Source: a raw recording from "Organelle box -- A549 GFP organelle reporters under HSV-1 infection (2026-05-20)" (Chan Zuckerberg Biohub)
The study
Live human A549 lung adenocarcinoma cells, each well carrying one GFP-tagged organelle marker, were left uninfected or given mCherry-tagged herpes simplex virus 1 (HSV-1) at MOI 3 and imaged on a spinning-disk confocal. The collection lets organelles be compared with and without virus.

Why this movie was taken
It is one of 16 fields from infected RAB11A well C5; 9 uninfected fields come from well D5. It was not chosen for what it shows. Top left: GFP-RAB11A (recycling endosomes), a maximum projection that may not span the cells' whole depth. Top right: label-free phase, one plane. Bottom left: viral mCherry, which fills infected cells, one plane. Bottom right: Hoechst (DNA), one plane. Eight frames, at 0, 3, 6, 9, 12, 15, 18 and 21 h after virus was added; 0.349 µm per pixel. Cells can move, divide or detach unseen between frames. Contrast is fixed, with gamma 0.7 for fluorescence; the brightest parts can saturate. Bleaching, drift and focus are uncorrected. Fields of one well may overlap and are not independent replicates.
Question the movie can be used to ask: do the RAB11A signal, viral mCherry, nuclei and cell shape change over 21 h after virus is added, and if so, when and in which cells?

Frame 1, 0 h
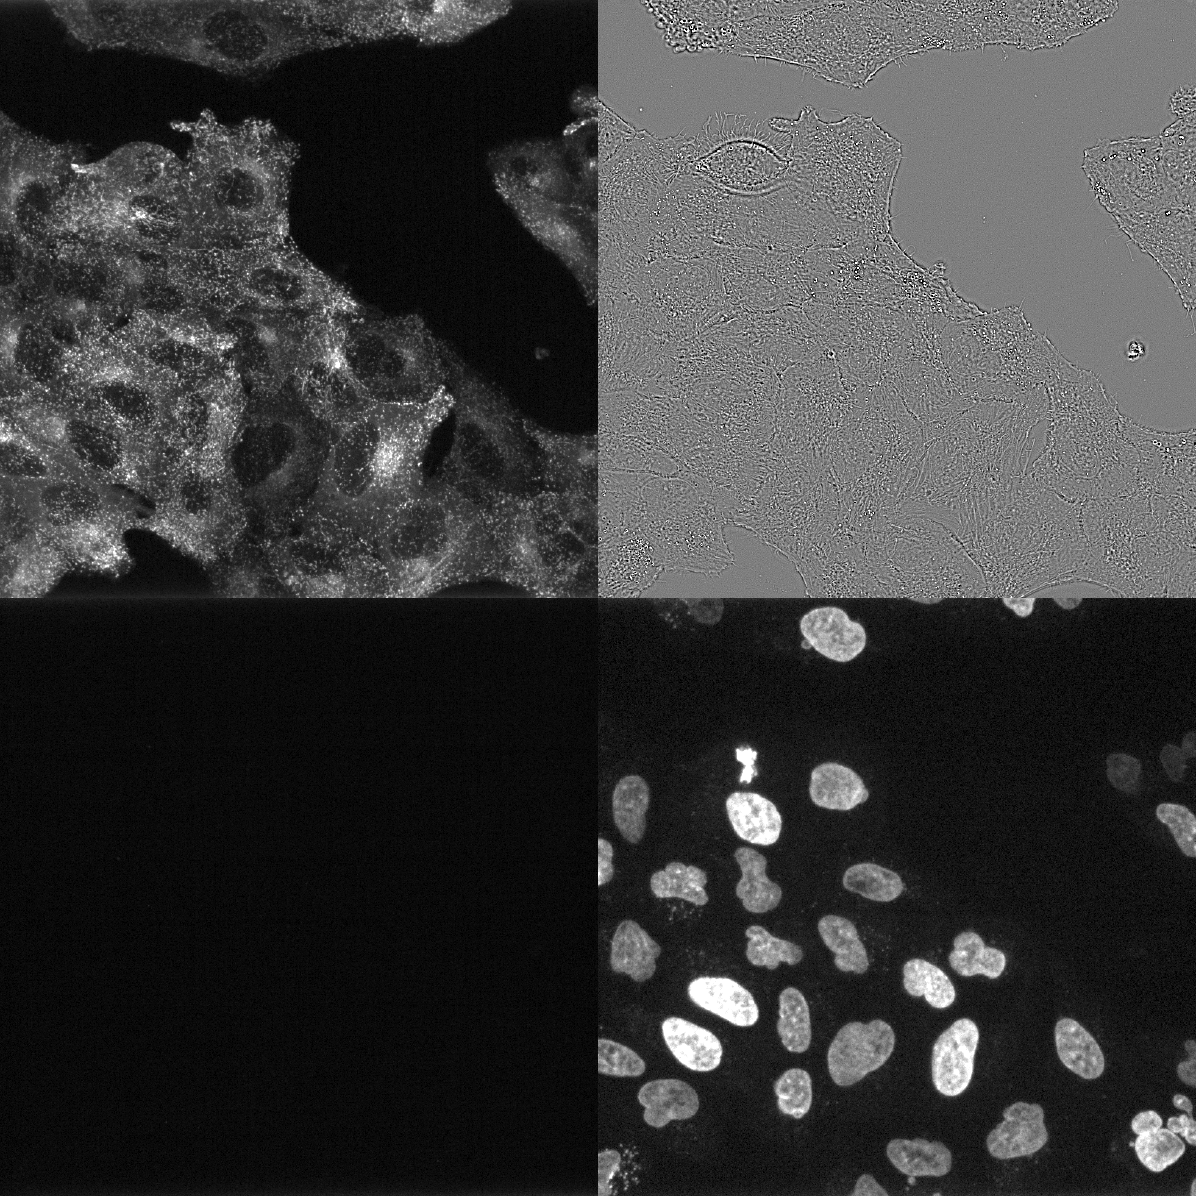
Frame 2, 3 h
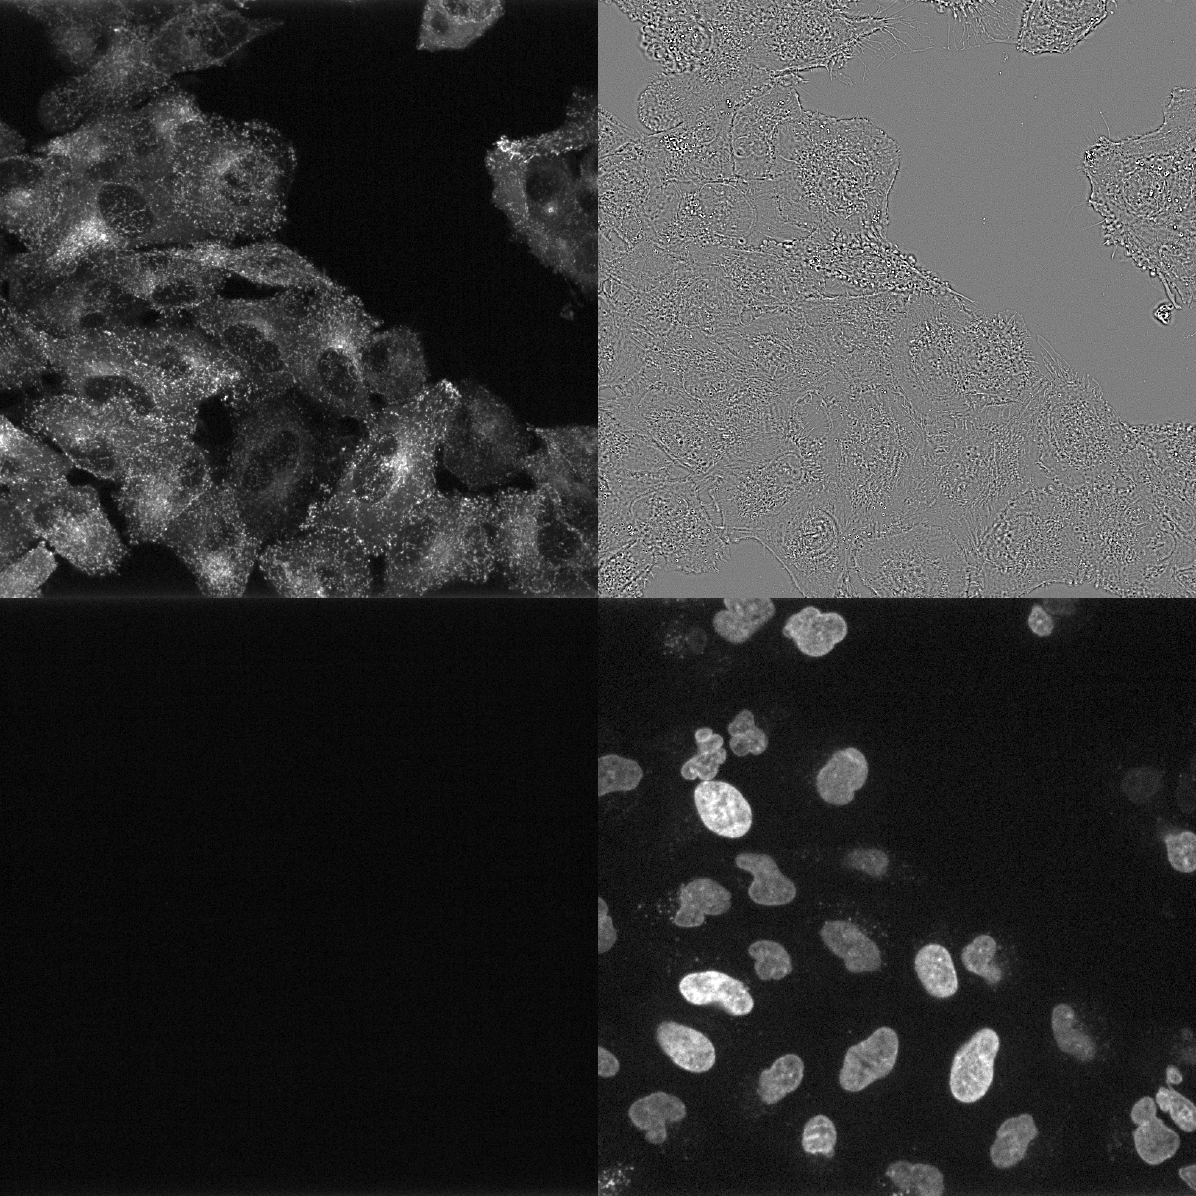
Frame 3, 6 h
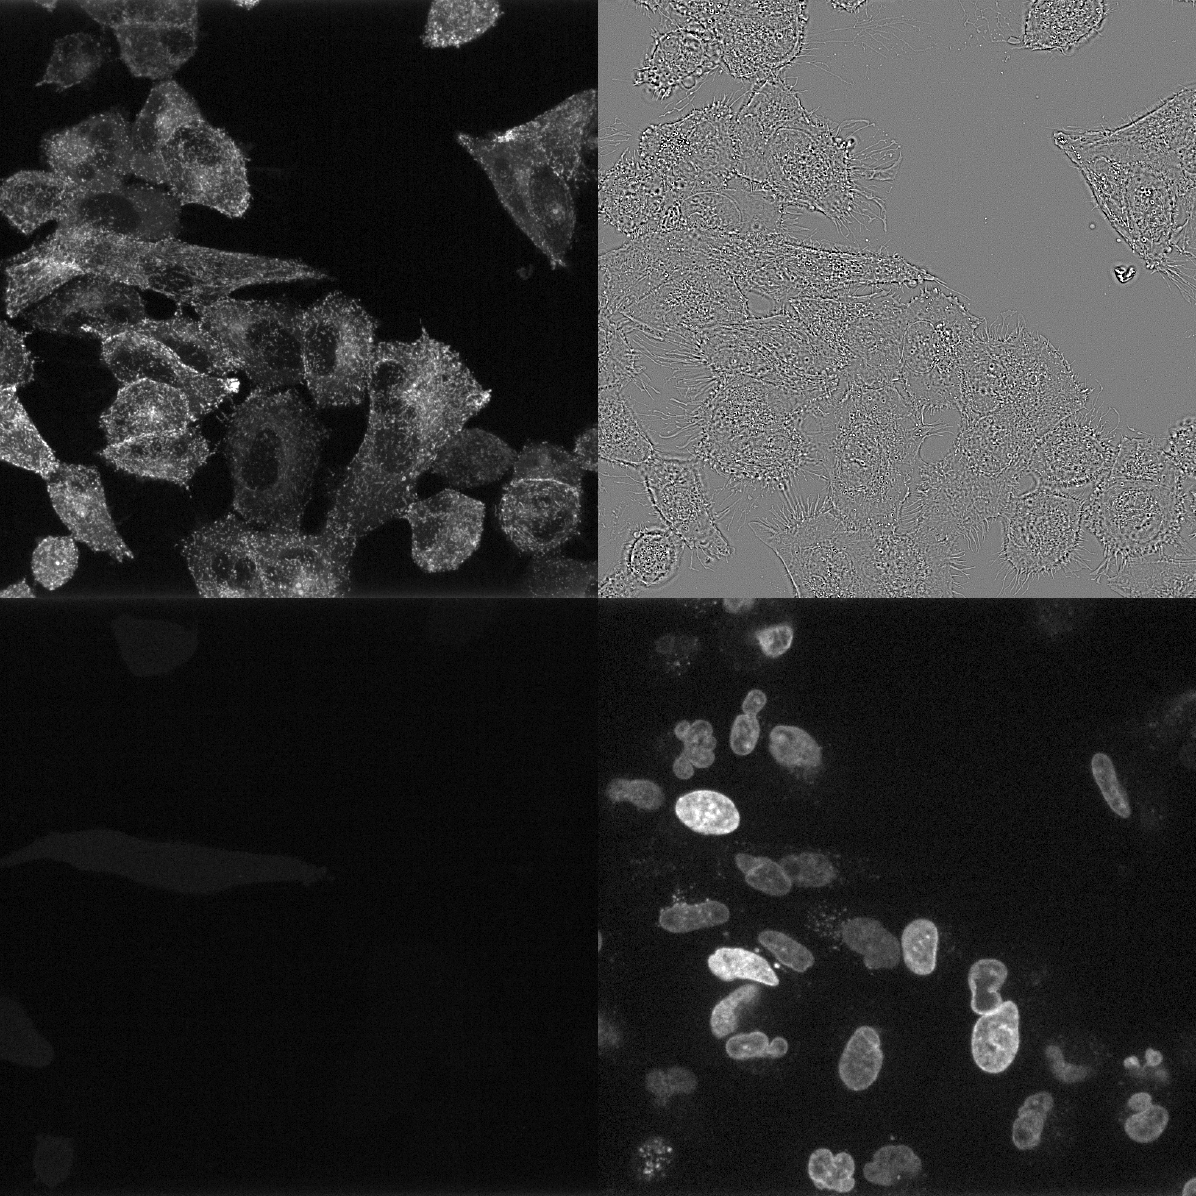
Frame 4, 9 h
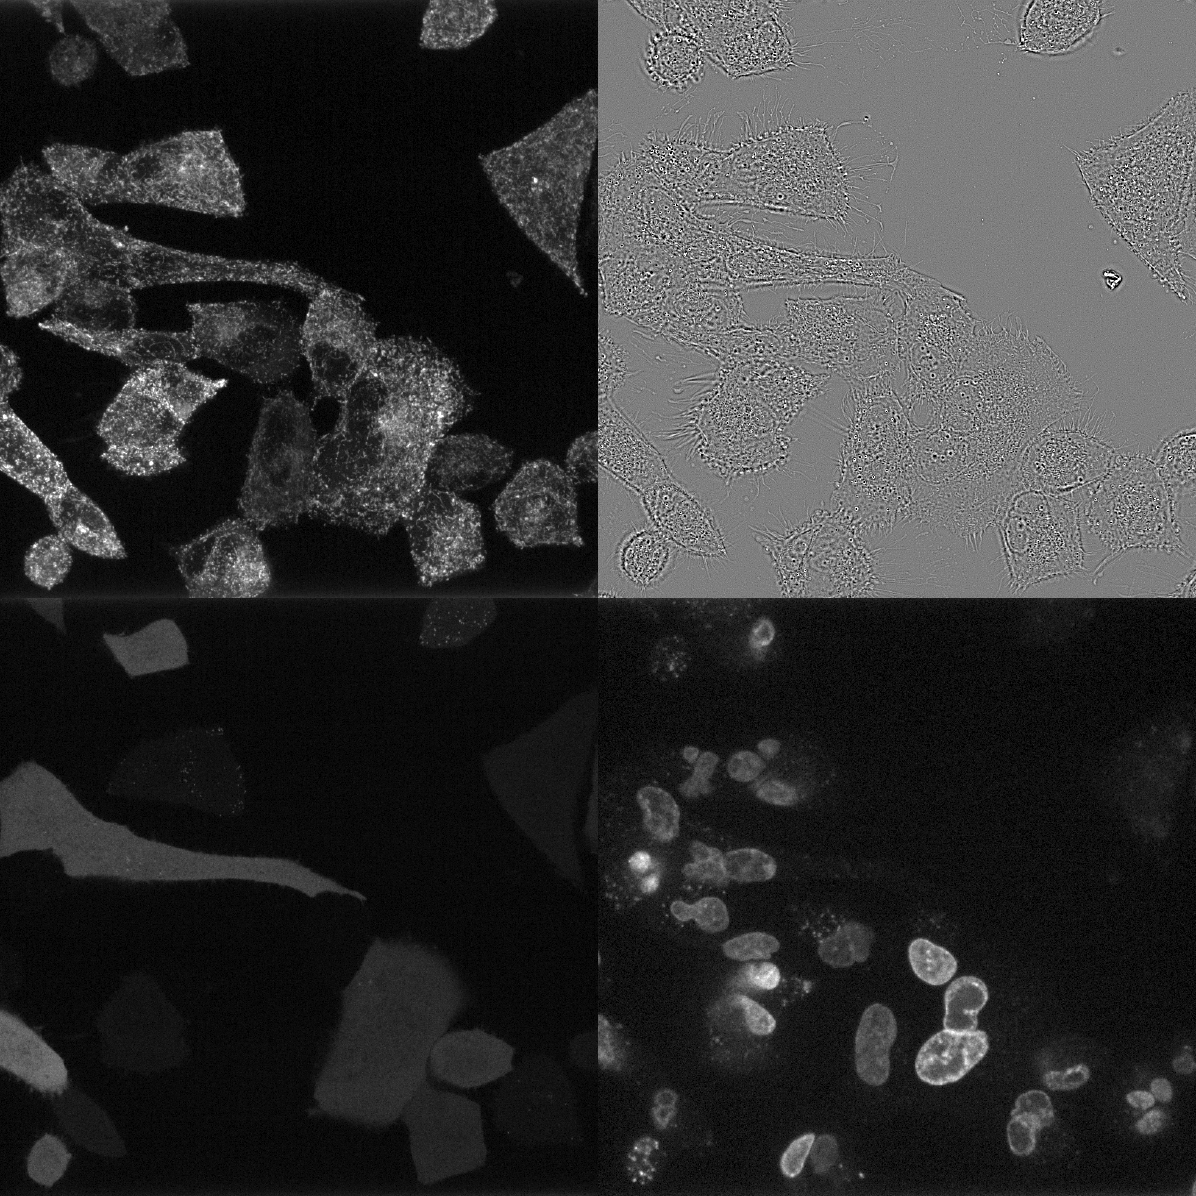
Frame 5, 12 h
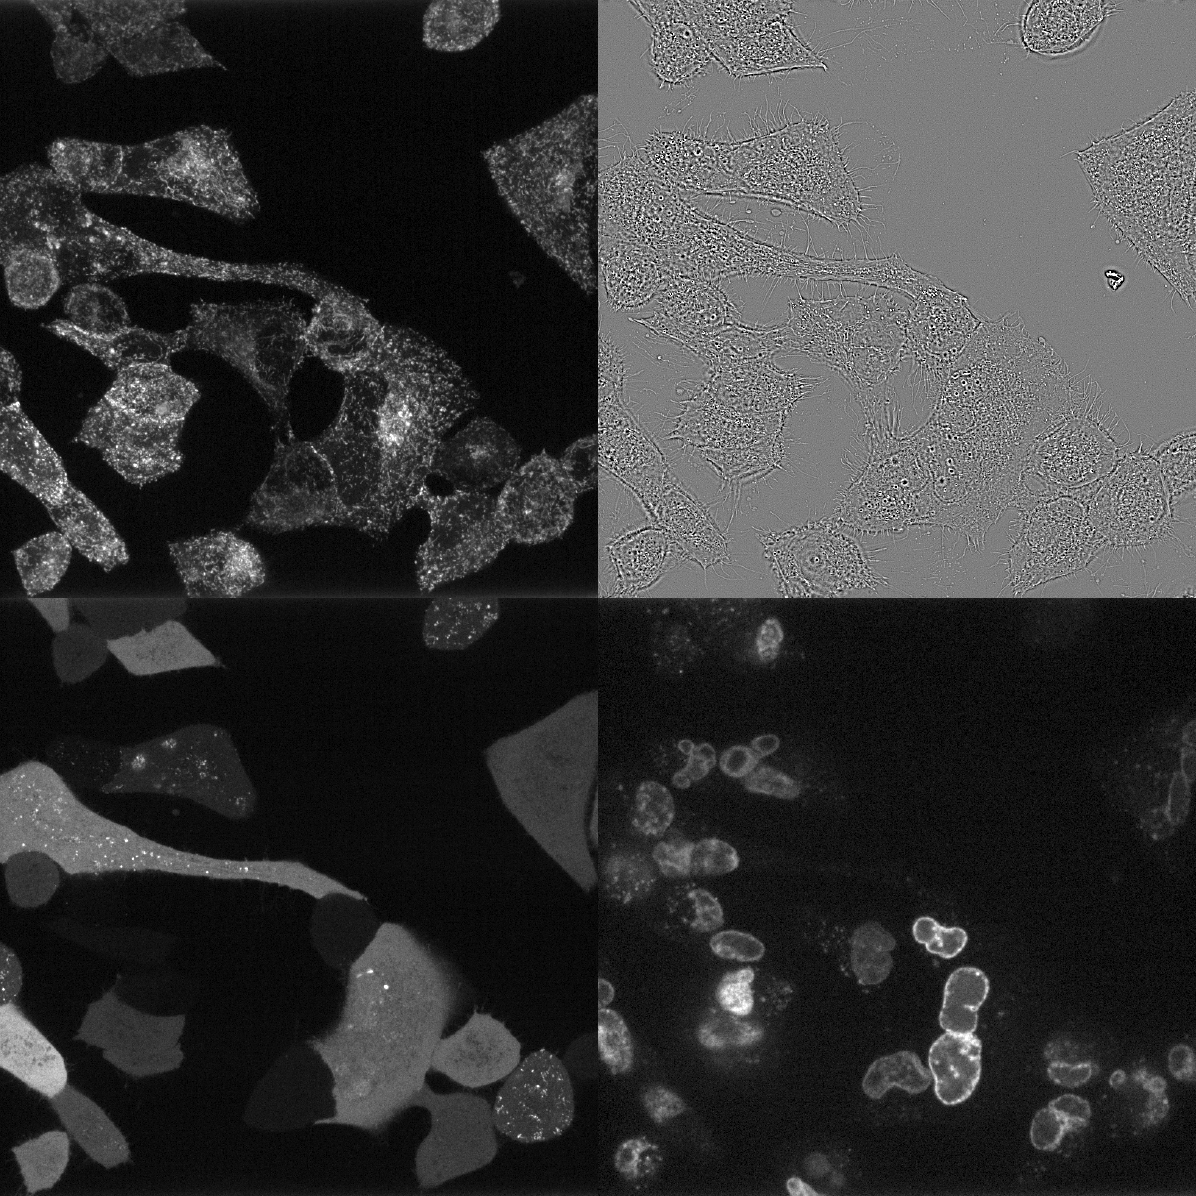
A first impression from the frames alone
Ring nuclei may descend from the cell caught in mitosis at inoculation, and every lobe hollows separately. Seen: compact chromosomes at 0 h are replaced at 3 h by two multilobed nuclei. Two multilobed clusters remain at nearly the same place through 6 and 9 h. From 12 h several lobes in each become separate Hoechst-bright rings with dim centres, close in time in both clusters and while mCherry is weak. Known: HSV-1 replication compartments push chromatin outward, and abnormal mitotic exit can leave multilobed or micronucleated cells. Inference: the ring cells are probably the mitotic daughters. Either each lobe supports its own replication compartment, or the lobes are linked or swell for a non-viral reason. A cell in mitosis at inoculation lacks an intact nuclear envelope, so viral genomes might be distributed differently among its lobes. The earlier notes describe the mitosis and the rings but do not connect them.

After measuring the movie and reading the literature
Lobed nuclei of a divided cell hollow lobe-by-lobe
One cell that was dividing when herpes virus was added was probably the parent of two cells with lobed nuclei, in which the DNA of 4 of 5 measured lobes had moved to the lobe's rim by 12 hours and of 5 of 5 by 18 hours, but infected lobed nuclei that had not just divided did much the same.

What would settle the idea cannot be run here: there is no viral-DNA, ICP8 or lamin label, no 3D Hoechst and no frame between 0 and 3 h. Cause and mechanism are untested.

What is seen is this. When virus was added, one cell near the upper edge was in mitosis; at 3 h two multilobed nuclei lay left and right of where its plate had been. Lineage is inferred from position and orientation, about 85%. After undoing the display gamma, I measured rim against centre in five lobes of these two clusters. None exceeded a ratio of 2 at 9 h, four of five did at 12 h, and five of five at 18 h. Bright septa separate the neighbouring rings measured in both clusters from 12 to 21 h, though only in one plane.

Viral mCherry was weak when the rings appeared, about 4% of its final level in the left cell. Inside both right rings it was three- to five-fold brighter than in cytoplasm at 12 h. Against this, the left rings showed no such enrichment at 12 or 15 h, so replication there is inferred from Hoechst alone. One lobe lagged, and one right lobe reached 1.87 at 6 h without mCherry before falling again.

Controls argue for infection and against a special role of mitosis. Uninfected divisions in D5_2 are also followed by multilobed nuclei, which look solid to 21 h; four of 36 lobe measurements passed the cut-off, three of them because the search fell into gaps between lobes. Automated measurements passed in 12 of 226 in two uninfected fields and 101 of 318 in four infected ones, with nuclei recurring across frames and one well each. In infected C5_6 and C5_13, lobed nuclei not seen in mitosis at inoculation passed in 13 of 22 hand-placed measurements at 12-18 h. One of these later became a continuous dumbbell, so ring-shaped lobes can belong to one connected nucleus.

The right daughter also shares an mCherry-continuous area with an interphase neighbour from 9 h. By fusion or overlap, its virus may not have arrived during mitosis.

Projection does not explain the rings: Hoechst is a single plane. But that plane can hide bridges and make a lobe look late.

The nearest paper opened, PMC6832731, shows host chromatin pushed to the nuclear edge as HSV-1 compartments grow from 6 to 11.5 h. What is left as new is only the lobe-by-lobe form. The record reports nothing on it. It is a tidy example of a known effect in oddly shaped nuclei; the mitotic link is one event.

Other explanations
1. Lobes are joined out of plane and one compartment spreads through a continuous nucleus. About 45%. For: single Hoechst plane; in C5_6 a nucleus near (265,400) shows two ring-like ends at 15 h (septum 330-364) but a continuous dumbbell at 21 h (septum down to 127). Against: this test finds septum loss there, yet no gap between the right pair or the left pair measured here at 12-21 h.
2. Mitosis at inoculation let viral genomes enter each lobe. About 7%. For: timing, n=1. Against: already lobed interphase nuclei ring too (13 of 22 lobes at 12-18 h).
3. Non-viral swelling or normal maturation of multilobed nuclei. About 5%. Against: D5_2 post-mitotic lobes (1 of 33 after excluding three misplaced centres, 4 of 36 without exclusion); 12/226 automated.
4. Ring cells are unrelated neighbours that moved in. About 15%. Against: positions match plate orientation; no other multilobed pair is nearby at 0 h. For: 3 h gaps.
5. Artefact of plane, gamma or Hoechst dimming. About 3% for the rings as a whole; gamma was undone, rim and centre are compared in the same image, and rings persist over four frames. A single-plane effect could explain the lagging left lobe.
6. Later infection, or virus received by fusion with the neighbour: open. The right cell is mCherry-positive by 9 h together with that neighbour, before its sister.

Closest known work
Nearest: PMC6832731 (opened by passages): HSV-1 replication compartments enlarge (10 to 110 cubic µm from 6 to 11.5 hpi) while host H2B is displaced into a peripheral layer. Same: process and approximate timing. Differs: describes a single enlarged compartment; my find words for mitosis, lobed and multinucleate nuclei hit nothing. Left as new: only that rings outline individual lobes of multilobed nuclei, including those of one probable pair of mitotic daughters.
PMC13757682 (review, opened by passages): chromatin pushed to the periphery; no hits for mitosis, micronuclei or lobed nuclei.
PMC13506004 (opened by passages): HSV-1 entry causes early nuclear DNA blebs, mostly lamina-free. Differs: here lobes precede rings and occur in uninfected wells.
PMC9431706 (opened by find words): only a reference list came back; not informative here.
PMC5473834, PMC5378911 (abstracts), PMC8123221 (abstract): marginalised chromatin and replication compartments.
No paper found on lobe-by-lobe HSV-1 replication or on cells in mitosis at inoculation, within the searchable open subset.

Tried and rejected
Watershed rim/centre ratio over all nuclei: mask-dependent, controls often 20-30% above its cut-off, and it did not separate C5_0 from controls; replaced by q. A ray-casting closed-ring detector fired on solid nuclei at 0 h, returned no printed counts, and was discarded. A bright nucleus at (150,115) in C5_6 at 0 h, followed as a possible second mitosis, shrank to a blurred body and gave no ringed daughters. The q search can slide into dark gaps between lobes (three control values of 26-95, probably also one C5_13 value of 5.34 at 9 h). Automated counts include touching nuclei and repeat nuclei across frames, so no significance test was made.

